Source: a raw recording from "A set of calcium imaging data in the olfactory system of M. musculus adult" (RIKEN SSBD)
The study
The authors use in vivo two-photon calcium imaging at several stages of the adult mouse olfactory system to compare activity during nasal airflow and during odors at several dilutions.

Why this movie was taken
It is one trial of a concentration series that also includes other dilutions, guaiacol mixtures and a blank. The mouse is tracheotomized, with artificial sniffing (one cycle per 0.6 s, inferred). GCaMP3 (brighter when calcium rises) is in mitral/tufted cells, probably their dendrites in glomeruli (inferred). The odor is a mixture containing acetophenone, 1:2700 (read from the file label; proportions unknown). Stimulus times are not recorded; onset at about 55 s is inferred from other trials, and the offset is unknown. Both panels show the same 509 x 24 µm strip, 0.66 µm per pixel. Top: fluorescence in gray. Bottom: dF/F against the mean of 48-53 s; black no change, red to yellow to white increases, blue to cyan decreases. 207 frames, 0.106 s apart, each the mean of 3 scans, cover 48.0-69.8 s of a 73 s recording. The narrow strip shows only part of each structure; smoothing blurs fine detail. Motion and bleaching are not corrected.

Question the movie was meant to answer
Does calcium in these cells change during this trial, and if so where, when and in which direction?

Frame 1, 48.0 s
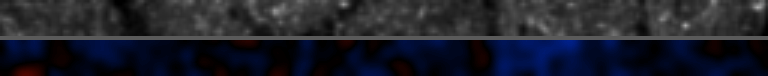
The strip crosses the olfactory bulb, probably through the glomerular layer, where GCaMP3 in mitral/tufted cells reports calcium in their dendrites. The finely mottled resting fluorescence fits tangled dendritic tufts. The dark gaps that divide it into domains are probably unlabelled periglomerular cells or blood vessels between neighbouring glomeruli, though a strip this narrow cannot show whole outlines.

In the mouse, sensory neurons expressing the same odorant receptor converge on one or a few glomeruli and release glutamate onto these tufts. Depolarization and spikes then bring in calcium, while periglomerular and granule cell inhibition can hold the output down. An odor mixture should therefore recruit some glomeruli and spare or suppress others. Airflow alone can also drive sensory neurons, which are partly mechanosensitive, so artificial sniffing may pace the bulb before any odor arrives. The trial asks what the acetophenone-containing mixture adds to that background.

The cells are now in their pre-odor state, about 7 s before the inferred onset. Calcium is close to its baseline mean almost everywhere, with small scattered deviations. One broad domain, bounded by a dark gap, sits modestly below its own mean. Because this frame belongs to the baseline window, that is probably a low point in ongoing or sniff-paced activity rather than odor-evoked inhibition; slight tissue motion could also contribute.

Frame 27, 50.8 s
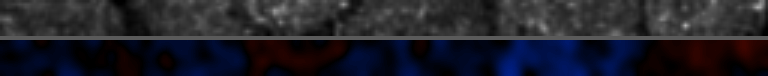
The mitral/tufted dendrites are idling to the beat of the airflow: calcium in every domain swings by a few percent about once per 0.6 s, the artificial sniff cycle. Six domains lie in order along the strip: one beyond the first dark gap, then three adjoining ones (first, middle and third), then the broad one across a sharp gap, and one at the far end. The broad domain that began below its mean is raised by 48.2 s, down by 48.5 s and up again near 48.8, 49.4 and 50.0 s, so its first low was one trough of this rhythm. It then sags below its mean for about a cycle and a half, and is low now.

The domains do not peak together. The middle domain rises when the third and the one beyond the first fall, while the broad domain follows the third by about 0.1 s. Airflow probably drives sensory neurons mechanically even without odor, as other work reports [PMC7378796], and each glomerulus could receive that drive, and its local inhibition, at its own time in the sniff.

The dendrites do not move sideways with the rhythm, though small focus shifts cannot be excluded. Swings of this size, at most about 10%, set the background an odor response must exceed.

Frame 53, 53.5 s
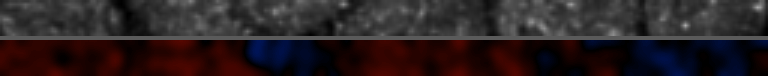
The mitral/tufted dendrites are still in their pre-odor state, following the sniff cycle with no lasting rise or fall. Calcium in the third domain, central in the strip, peaks near 51.2, 51.7, 52.3, 53.0 and 53.5 s and falls below its mean between. The middle domain does the reverse, peaking near 51.4, 52.0, 52.7 and 53.2 s. The broad domain across the sharp gap peaks about 0.1 s after the third and reaches its highest level, about 9%, near 53.1 s.

Each domain keeps the same place in the cycle throughout, as expected if every glomerulus receives airflow-driven input with its own delay, or if lateral inhibition through periglomerular and short-axon cells pushes neighbours apart. Sniff-linked movement would also be regular, by carrying one domain into focus and another out. However, the dendritic texture does not shift sideways with the rhythm, and the phase changes abruptly at the domain borders, which favours separate synaptic drive.

The swings stay within about 10% of baseline. An odor response should outgrow them, outlast a cycle or change a domain's place in it.

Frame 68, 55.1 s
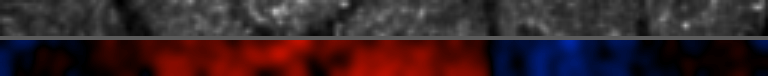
The mitral/tufted dendrites have probably begun to respond to the odor: between 55.0 and 55.1 s, calcium rises together in the three adjoining domains to about 13-15%, more than in any swing since 53.5 s. Until then, they only followed the sniff cycle. The middle domain reached 9% at 54.5 s and again at 55.0 s, its usual place in the cycle, but the first and third domains were slightly below baseline at 55.0 s, so their rise is the new event.

The timing fits the inferred onset near 55 s. Sensory axons carrying odor input would release glutamate onto these tufts, and depolarization and spikes would let calcium in within a fraction of a second. The rise stops sharply at the dark gap beside the broad domain and spares the one at the far end, as expected if neighbouring glomeruli have different receptors.

The broad domain is low as the others rise. This could be lateral inhibition, but it was similarly low at 54.6 s. Movement seems less likely to explain the large rise, since the dendritic texture stays in place, but one frame cannot show that it lasts.

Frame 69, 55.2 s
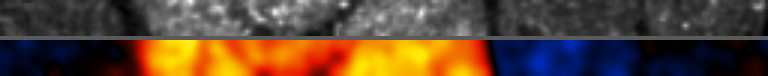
The mitral/tufted dendrites in the three adjoining domains are now strongly activated: within about 0.1 s their calcium climbs to 64, 43 and 65%, far beyond any pre-odor swing, and GCaMP3 brightens visibly in the raw signal. The dendritic texture stays in place, which makes movement a poor explanation and supports an odor response. A near-synchronous volley from sensory axons, probably as one sniff delivers odor, could depolarize the tufts and drive bursts of spikes, with GCaMP3 slightly lagging the calcium.

The rise is uneven. Tufts along the outer edge of the first domain, weak at 55.1 s, are now among the strongest, while the middle domain gains less. Its resting brightness is close to its neighbours' and its raw gain is also smaller, so it probably receives less drive or more inhibition. The active region ends sharply at dark gaps on both sides, as expected if the flanking glomeruli receive less effective odor input.

The domain across the sharp gap stays below baseline but does not clearly fall further as its neighbours surge, so lateral inhibition remains unproven.

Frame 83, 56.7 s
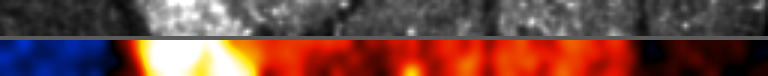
The odor response is now splitting into separate time courses, so the mitral/tufted dendrites of each domain probably follow their own balance of input and inhibition. The first domain peaks near 55.4 s at about 130%, sags to about 50% by 55.9 s, then climbs to about 140% by 56.6-56.7 s. The third reaches about 140% near 55.6 s, then falls steadily to about 26%, with one small spot, perhaps a process or cell, staying brighter. Fast adaptation of sensory neurons or periglomerular inhibition could cut it short. The middle domain instead follows the sniffs, peaking near 55.3, 55.8 and 56.4 s at 50-64% and dropping to about 30% between, as if each sniff delivers a fresh volley.

Inhibition appears on both flanks. Across the sharp gap, calcium stays about 10% below baseline until 55.9 s, missing the sniff peak due near 55.4 s. It then reaches 13% at 56.1 s, slips back and rises clearly, to about 33%, at 56.7 s. Weaker sensory drive could delay it, as could early inhibition that later lifts.

Beyond the first domain, calcium sinks to 11% below baseline by 55.8 s and stays there, and its sniff rhythm disappears. Loss of ongoing, airflow-driven activity under inhibition would do both; bleaching or drift would not stop the rhythm.

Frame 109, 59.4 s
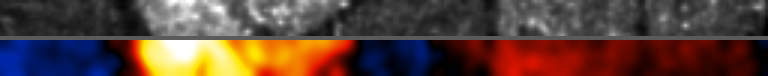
The mitral/tufted dendrites have settled from a shared onset into three kinds of response: sustained excitation, sniff-by-sniff excitation and suppression. The first domain stays near 140% until about 57.9 s, then weakens slowly to 110-130% while dips appear once per sniff, which suggests continued odor drive. The third keeps falling, with its core below baseline by about 57.3 s and near -13% by 58.4 s; its spot fades later, gone by about 58.5 s. Periglomerular inhibition after the early burst is plausible.

The middle domain peaks on every sniff at about 50%, near 57.0, 57.6, 58.2, 58.8 and 59.4 s. The one across the sharp gap also peaks on every sniff, at about 40%, but some 0.3 s later. Before odor the middle domain peaked at a different point, shifted by about a third of a cycle, whereas the far-end domain has kept its timing. Odor-driven volleys are therefore probably replacing airflow-driven ones at their own delay; mitral cells are known to shift their sniff timing during odor [PMC7378796].

Beyond the first domain, calcium stays flat at about -11% with almost no rhythm, although neighbouring tissue pulses strongly. That argues against a field-wide focus movement and for suppression. The far-end domain grows to peaks of 15-19%, beyond its earlier swings.

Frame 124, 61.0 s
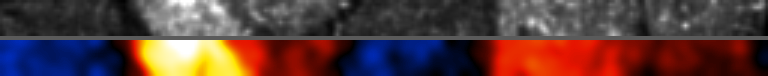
The mitral/tufted dendrites hold their mixed odor response, still paced by the sniff. Calcium in the middle domain peaks near 59.4, 60.1 and 60.6 s at about 50% and drops to about 20% between, falling to 16% at 61.0 s. The domain across the sharp gap peaks about a quarter-second later, near 59.7, 60.3 and 60.9 s, with the far-end domain close behind it. The third domain, mostly below baseline, rises briefly with the middle one, perhaps from its own weak input or from light reaching it out of focus.

Each glomerulus keeping a fixed delay after the sniff fits sensory volleys and local inhibition arriving in a set order. The falls take about 0.3-0.4 s, which GCaMP3 can follow: in beating heart cells its signal decays in about 0.2 s [PMC4630588]. Small focus shifts may add to the swings, but need not be invoked for their speed.

The first domain stays strongly active but is weakening slowly, and its sniff dips deepen, reaching 107, 100 and 89% near 59.5, 60.1 and 60.7 s. Its input may be adapting, or its indicator may be leaving saturation so that the rhythm shows again. The domain beyond it stays at about -10% with no rhythm, so its suppression is steady.

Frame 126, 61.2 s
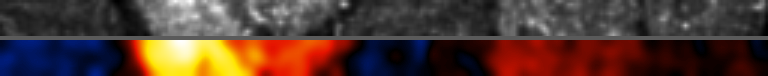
The mitral/tufted dendrites go through another turn of the sniff cycle, but the middle domain's share of it is weaker. Its calcium jumps from 16 to 31% within about 0.1 s of 61.0 s and reaches only 35% by 61.2 s, against about 50% on earlier sniffs. A volley from sensory axons could produce so quick a rise; a smaller one suggests less odor input on this sniff, or more inhibition. The domain across the sharp gap falls to 16% and the far-end domain sinks almost to baseline, as they do at this point in each cycle. The third again moves with the middle one, recovering from about -7 to -2%.

This high comes about 0.6 s after the one at 60.6 s, as sniff-paced input predicts. A curved process at the middle domain's edge becomes more distinct as the domain brightens. That could be its own calcium, or a small sniff-linked focus shift.

The first domain stays strongly active while entering its usual dip, from 111 to 96%. The one beyond it is still suppressed, though it edges up from -11 to -8%, the first sign of movement since about 56 s.

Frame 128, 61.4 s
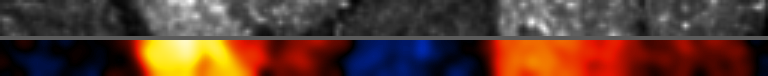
Suppression begins to lift beyond the first domain while the other mitral/tufted dendrites swing through the next part of the sniff cycle. Over about 0.2 s, calcium there climbs from -8 to -2%, in patches, after more than 5 s held near -11%. If inhibition driven by the odor was holding this glomerulus down, that inhibition is now weakening.

Calcium in the domain across the sharp gap climbs from 16 to 39%, first and most strongly beside the gap and then across its width, as its bright processes intensify in place. The far-end domain follows weakly. Over the same steps the middle domain drops to 16%, and the third slips further below baseline. This is the order seen on every recent sniff, plausible for a volley of sensory input that reaches the glomerulus across the gap later than the middle one. Small sniff-linked focus shifts may exaggerate the opposition.

The first domain dips to 81%, its lowest since the early sag near 56 s, and barely recovers by 61.4 s. It is still strongly active, but with the weak middle-domain peak at 61.2 s this hints that odor drive is beginning to fail.

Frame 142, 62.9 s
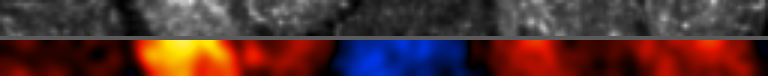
The whole network of mitral/tufted dendrites changes state between about 61.2 and 62.2 s, most simply because the odor has ended, after roughly 6 s. The middle domain loses its excitation, skips the sniff peak due near 61.8 s and sinks to about -9% by 62.1 s; it then pulses again, but only to about 15% at 62.4 and 62.9 s. Beyond the first domain, calcium escapes suppression, reaching 12% by 62.0 s, and its sniff rhythm returns. A glomerulus freed from inhibition would regain its airflow-driven activity and could overshoot.

Excitation in the first domain decays in sniff-paced steps, from 96% at 61.6 s to 77% at 62.2 s and 66% at 62.8 s. That slow fall could be odor lingering in the mucus or continued firing. The domain across the sharp gap still peaks at 44 and 41% at 61.5 and 62.1 s before declining, and the far-end domain rises to its highest so far, 22-26%. Some mitral/tufted cells are known to respond to falling odor concentration [PMC6397952], and loss of inhibition could do the same.

The third domain stays down, deepening from about -10 to -13%, and no longer swings with the middle one. Its inhibition, or reduced sensory input, apparently outlasts the odor.

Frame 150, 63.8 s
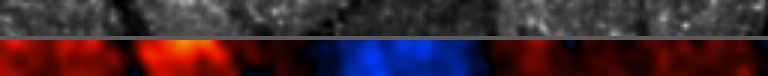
The odor response is decaying in the excited glomeruli, while suppression in the third domain holds. Sniff peaks in the first domain shrink from 66% at 62.8 s to 54% at 63.5 s, and the trough now is only 27%, with a small zone still strongly active. Across the sharp gap, calcium peaks at 21% near 63.2 s, reaches almost baseline by 63.7 s and recovers only to about 10%. The far-end domain also declines from its high. The gradual fall over several sniffs fits odor drive that has stopped and is clearing.

The sniff rhythm now runs through most of the strip. The domain beyond the first, freed from suppression, swings between about 7 and 19%, opposite to the first and middle domains, which peak near 62.9 and 63.5 s. Those two were nearly opposite during the strong response, so the middle domain's place in the cycle is moving as the odor drive fades. A changing phase fits sensory volleys giving way to airflow-driven input better than it fits a fixed sniff-linked movement.

The third domain sinks to -15% and shows almost no rhythm while its neighbours pulse. As with the earlier suppression beyond the first domain, low calcium without sniff swings points to silenced activity rather than drift.

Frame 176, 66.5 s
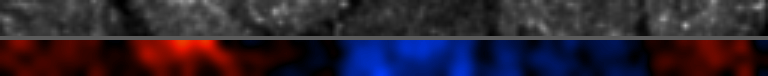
The excited glomeruli are winding down toward baseline, each still pulsing with the sniff. Peaks in the first domain shrink smoothly, from about 42% at 64.0 s to 31% at 64.5 s, 24% at 65.2 s and 18% by 66.4 s, with only a patch still strong. The middle domain's peaks fade from 13 to 1% on successive sniffs. Across the sharp gap they fall from 10% to about 0, and the troughs reach -8%, leaving the glomerulus slightly below baseline on average. Fading sensory drive with lingering periglomerular or granule cell inhibition could produce this small undershoot. Bleaching is a poor explanation, because the blank trial of the same field holds its baseline here.

The third domain stays at about -15% and is almost free of sniff swings throughout, so its suppression outlasts most of the first domain's excitation by now.

The domain beyond the first keeps peaking at 15-19%, with troughs near 5%, above its pre-odor level; rebound after suppression, or raised airflow-driven activity, could explain that. The far-end domain peaks at 13-15% until 65.2 s, then declines. The middle domain's timing continues to move back toward its pre-odor place in the cycle, as expected if airflow again becomes its main drive.

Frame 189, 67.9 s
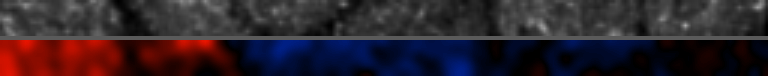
The mitral/tufted dendrites now show little of the original odor pattern: the first domain keeps only a small rise of 6-15%, strongest in a patch, while the domain beyond it has become the most active. Calcium there surges at 66.7, 67.3 and 67.9 s, to about 15-20%, falling between but staying above baseline. That 0.6 s spacing matches the sniff cycle. The first, middle and far-end domains tend to move oppositely.

The raised level beyond the first domain could be rebound excitation after its long suppression, with sniff-paced input on top. Its falls take 0.2-0.3 s, brisk but not out of reach for GCaMP3. A process there becomes more distinct at the highs, which could be its own calcium or a small focus shift, and slow focus drift may add to the raised level.

The third domain stays below baseline but rises from about -14% to -10% at 67.3 s and -6% at 67.9 s, and small sniff swings are coming back with it. Recovery of level and rhythm together is what easing inhibition would give. Across the sharp gap, calcium peaks near baseline on each sniff and dips to about -6 to -8% between.

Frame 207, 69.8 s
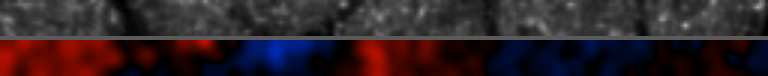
The third glomerulus escapes its long suppression as the remaining odor response fades. Its mitral/tufted dendrites peak once per sniff, near 0% at 68.5 s, 7% at 69.1 s and 13% at 69.7 s, with lows rising from -11 to -4% and the strongest gain on the side facing the middle domain. Level and sniff rhythm return together, as released inhibition would allow, and the overshoot could be rebound firing. Its processes sharpen at the highs, so focus may contribute a little.

Beyond the first domain, calcium still peaks about every 0.6 s at 13-18%. Its lows at 68.8 and 69.5 s come near baseline, but its mean stays about 11% above, as it has since about 63 s. In the blank trial this domain also drifts up by about 6% late on, so only part of that rise need follow from the odor.

The middle domain is back at its pre-odor place in the sniff cycle, now slightly below baseline, and the domain across the sharp gap stays mostly below too. The first domain's rise shrinks to patches by 69.8 s, about 3% overall. It still peaks opposite to the domain beyond it, although the two rose together before odor, so its sniff timing has not fully recovered.

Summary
Each glomerulus collects axons from sensory neurons sharing one receptor. Their glutamate depolarizes mitral/tufted dendrites and lets in calcium, while periglomerular and granule cells restrain the output. GCaMP3 therefore reports the balance of drive and inhibition.

From 48.0 to 55.0 s, calcium in every domain swung by at most about 10% at 0.6 s, the sniff cycle, each domain at its own phase. At 55.0-55.2 s, three adjoining domains, probably glomeruli, rose together up to sharp gaps, then diverged. The first reached about 140%, stayed high until about 61 s and decayed to about 3% by 69.8 s. The third reached 140% near 55.6 s, fell below baseline by 57.3-57.7 s and stayed mostly low, near -15% after 63 s, until about 69 s. The middle domain pulsed to about 50% on every sniff.

The domain across the sharp gap dipped first, then pulsed from 56.7 s to about 63 s. The domain beyond the first sat at -11%, without rhythm, from 55.8 to 61.1 s. At 61.2-62.2 s the middle domain lost its excitation and the one beyond the first escaped suppression, so the odor probably ended near 61 s.

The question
Yes, in both directions. Three adjoining domains brighten together at 55.1-55.2 s, far beyond any pre-odor swing, with dendritic texture in place, and the domain across the gap follows about a second later. The domain beyond the first falls within 1 s of onset, and the third turns from excitation to dimming. Both lose their sniff rhythm while low, which drift or bleaching would not cause, so suppression is likely.

The blank trial of the same field shows only small rises after 55.3 s (about 25-30% at most, in the first and third domains), no middle-domain rise and no loss of rhythm. Three other odor trials repeat the burst and dimming, the suppression beyond the first domain and the change near 61-62 s. The odor therefore probably caused the main changes. Stimulus times are still inferred, and one mixture trial cannot show which component did it.

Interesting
1. Suppression silences the sniff rhythm: the domain beyond the first during odor, the third for seconds afterwards. I am fairly confident of the suppression, less of its cause, which could be periglomerular inhibition or reduced sensory release. Imaging sensory axon terminals and blocking GABA receptors locally would separate these.

2. Odor changes when in the sniff a glomerulus peaks. The middle domain shifts by about a third of a cycle and drifts back by about 68 s, while the far-end domain keeps its timing; odor-driven shifts in mitral cell timing are known [PMC7378796]. A fixed sniff-linked movement would not do this, and swings of 0.2-0.4 s are within reach of GCaMP3 [PMC4630588]. Recording sniff phase, with a calcium-insensitive red reference, would test it.

3. The domain across the gap lags its neighbours. Its first weak rise comes about 0.8 s after theirs here and also at 1:900, and in the odor trials it first dips 11-16% below baseline. That favours early inhibition that lifts over weak sensitivity alone, though its clear rise does come sooner at 1:900. Imaging its axon terminals would show whether its input is also late.

